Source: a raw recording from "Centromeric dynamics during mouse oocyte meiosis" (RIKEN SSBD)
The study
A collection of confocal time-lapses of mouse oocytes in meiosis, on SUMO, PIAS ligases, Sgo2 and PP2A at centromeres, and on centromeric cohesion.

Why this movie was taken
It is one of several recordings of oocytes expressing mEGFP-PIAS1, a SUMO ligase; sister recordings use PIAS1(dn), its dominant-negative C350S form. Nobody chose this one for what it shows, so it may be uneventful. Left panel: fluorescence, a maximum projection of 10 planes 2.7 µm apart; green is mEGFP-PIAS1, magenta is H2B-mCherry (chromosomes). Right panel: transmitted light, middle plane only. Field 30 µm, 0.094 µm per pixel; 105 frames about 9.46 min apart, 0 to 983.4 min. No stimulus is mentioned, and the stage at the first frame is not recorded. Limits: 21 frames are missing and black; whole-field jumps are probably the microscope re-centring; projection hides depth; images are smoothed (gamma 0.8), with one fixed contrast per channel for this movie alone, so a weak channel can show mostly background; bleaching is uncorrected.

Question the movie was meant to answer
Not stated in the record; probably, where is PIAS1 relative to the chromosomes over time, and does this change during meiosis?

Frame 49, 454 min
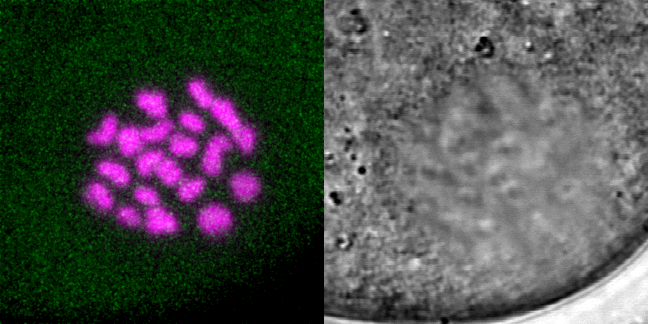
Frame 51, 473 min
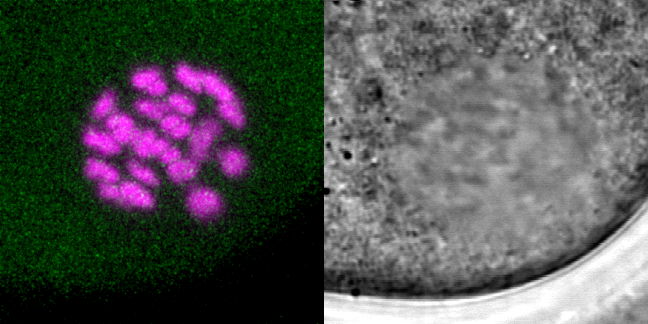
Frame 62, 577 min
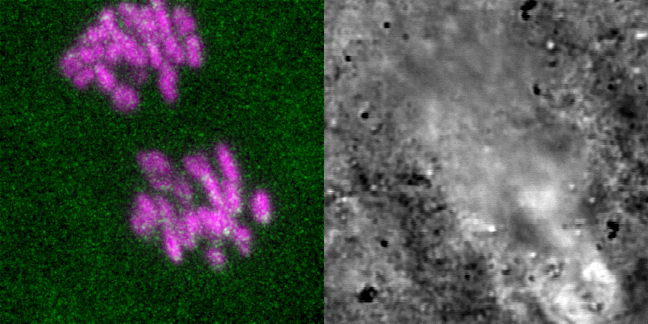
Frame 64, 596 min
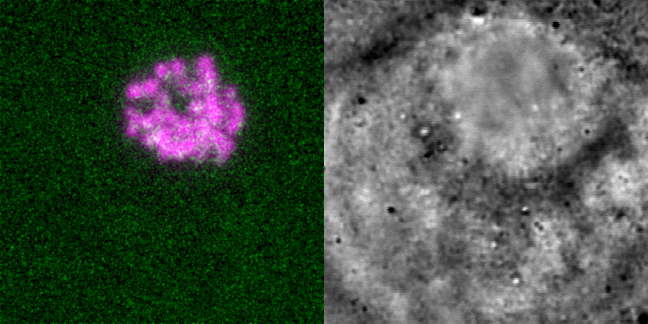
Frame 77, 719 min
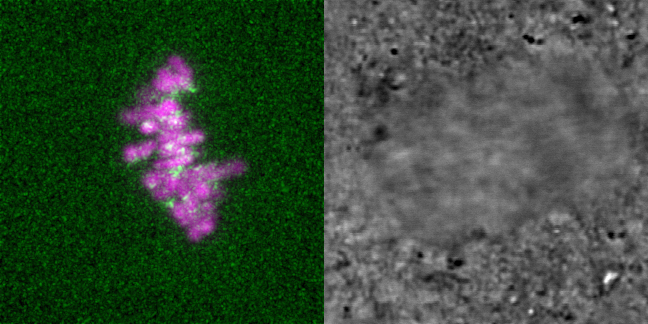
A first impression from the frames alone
MEGFP-PIAS1 forms a transient hollow cup on the oocyte side of the closing midzone. Seen: at 615 and 624 min a grainy U-shaped arc about 6 µm wide, almost free of H2B-mCherry, opens toward the oocyte chromosomes and bulges toward the neck. By my notes it was absent at 605 min and not seen beside the set at 671 min. There is no matching arc on the polar-body set. Known: a worm PIAS ligase reaches the oocyte spindle midzone (PMC5222697). Inference: PIAS1 may load onto central-spindle or midbody material, here one-sided. A cup with a clear interior could also be a membrane or ER cap, or a ring-complex-like shell that moves onto the chromosomes before the 671 min patches. My notes record a similar arc in one sister recording and none in the two dominant-negative recordings viewed.

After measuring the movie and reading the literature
SUMO ligase PIAS1 at a dividing egg's midbody
In both of the two mouse eggs filmed dividing with the normal form of the tagged SUMO ligase PIAS1, the protein briefly gathered into a cup about 6 µm wide between the two chromosome sets, bulging toward the polar body, which resembles the recently described 'midbody cap' although no midbody marker was imaged.

No midbody marker, membrane dye, mEGFP-only control or endogenous PIAS1 staining exists here, so what follows is location and timing; identity is inferred.

When a mouse oocyte expels its first polar body, the two chromosome sets stay joined by a bundle of microtubules that is squeezed into a midbody. In both dividing oocytes with wild-type mEGFP-PIAS1 (2 of 2), the protein appears in that bridge. In L16 a cup 6 µm wide is present 38 and 47 min after the first anaphase frame and absent in the frames before. It is about four times brighter than cytoplasm, low in histone, lies in the closing neck and bulges toward the polar body.

The first reader placed it on the oocyte side and considered a shell that moves onto the chromosomes. L17 argues against that. There the object stands clear of both sets. It appears about 28 min after anaphase, peaks at 38-66 min, shrinks, and becomes a thin plate at the oocyte/polar-body boundary, while the oocyte chromosomes carry their own PIAS1 patches. In L16 the matching frames are black, and the speck left afterwards is no better than control specks. Maximum projection could not create the signal, but a tilted ring, disc or dome could project as a cup, and in L17 the peak shape is partly a filled disc. Apparent contact with chromosomes in L16 may be overlap.

The course closely follows the meiotic midbody cap described with MKLP1 and RACGAP1: bulging to the polar body, formed by 1 h, gone by about 2 h 20 min, leaving a remnant (PMC10654508). A membrane or ER cap is less likely but not excluded, and an overexpressed fusion may simply stick to dense midbody material.

The catalytic mutant does not settle mechanism. In 1 of 1 dividing C350S oocytes there is no cup of wild-type strength. But that fusion shows no chromosome binding either (0.9-1.1 times cytoplasm), and its green was still low at that time. Low expression or general loss of localisation explains this as well as activity dependence. Three other movies showed no division.

A PIAS ligase at an oocyte midzone is known in worms (PMC5222697, PMC6679583). Against a SUMO role, mouse SUMO-2/3 was reported only on chromosomes at anaphase I (PMC11496499). I found no report of PIAS1 at the mammalian meiotic midbody, but the source paper could not be opened and its Fig. S2C may show it. What is left as new is a candidate passenger in a described structure. Staining endogenous PIAS1 with MKLP1 and SUMO-2/3 in telophase I would settle it.

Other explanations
1. Membrane, cortex or ER cap at the furrow, not PIAS1-specific (12%). For: cup outline in a closing neck; no membrane or mEGFP-only control. Against: no other membrane or cortex is green. The absence in L20 is only weak evidence (see 4).
2. A shell that moves onto the chromosomes and becomes the centromeric patches (3%). Against: in L17 it moves to the boundary, away from the oocyte chromosomes, and coexists with the patches. In L16 the deciding frames are black.
3. Autofluorescent debris or imaging artefact (2%). Against: same timing, size and polarity in two oocytes, consecutive frames.
4. For the C350S difference: low expression or general loss of localisation, rather than a need for ligase activity at the bridge. For: L20 green on chromosomes is 0.9-1.1 times cytoplasm (wild type 1.4-2.6), so the fusion binds nothing visible; its cytoplasmic green was only 8-22 units at frames 53-60 and rose to 37 by frame 75 in its own display scale. This is at least as likely as activity dependence.
5. Overexpressed fusion sticking to dense midbody material without function (about 35%, compatible with the best explanation).

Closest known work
NEAREST: PMC10654508 (passages opened): mouse oocyte meiotic midbody cap of MKLP1 and RACGAP1, bulging to the polar body, formed by 1 h, gone by about 2 h 20 min, remnant between egg and polar body. Same shape, polarity and timing; the passages returned do not mention PIAS or SUMO (both were search words). Left as new: tagged PIAS1 as a candidate passenger.
PMC5222697 (opened): worm GEI-17/PIAS goes from the midbivalent ring to the meiotic midzone and fades by late anaphase. Same family and division; differs in species and timing, no cap described in the passages read.
PMC6679583 (opened): worm SUMO and GEI-17 between separating chromosomes peak in early anaphase. Same family; here the signal comes at furrow closure.
PMC11496499 (opened): mouse anaphase I SUMO-2/3 only on chromosomes, Aurora B at the midzone. Same cell; speaks against strong midzone SUMO-2/3 at that stage; telophase not addressed in the passages read.
PMC10979585 (abstract only): KIFC3 goes from centromeres to the midbody at telophase I in mouse oocytes; a similar path for another protein.
PMC13689505 (abstract only): review of midbody remnants.

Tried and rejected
Debris or noise: rejected by repeat in L17 and no detection in frames 60-65. Bleed-through from H2B-mCherry: red is low in the cup while the bright red polar-body set is barely green. Shell loading onto chromosomes: rejected by L17's course. Activity dependence from L20: downgraded after a check showed no chromosomal binding and low early green. The first off-chromosome scan also triggers on chromosome tips in other movies, so it was checked by eye. L16 late remnant: not established, control frames give specks too. The broad detector gives scores up to 1.7 at cell edges before division in both L16 and L20, so only frames 55-66 of L20 were used with it. L6, L5, L30 not used as negatives: no division seen.

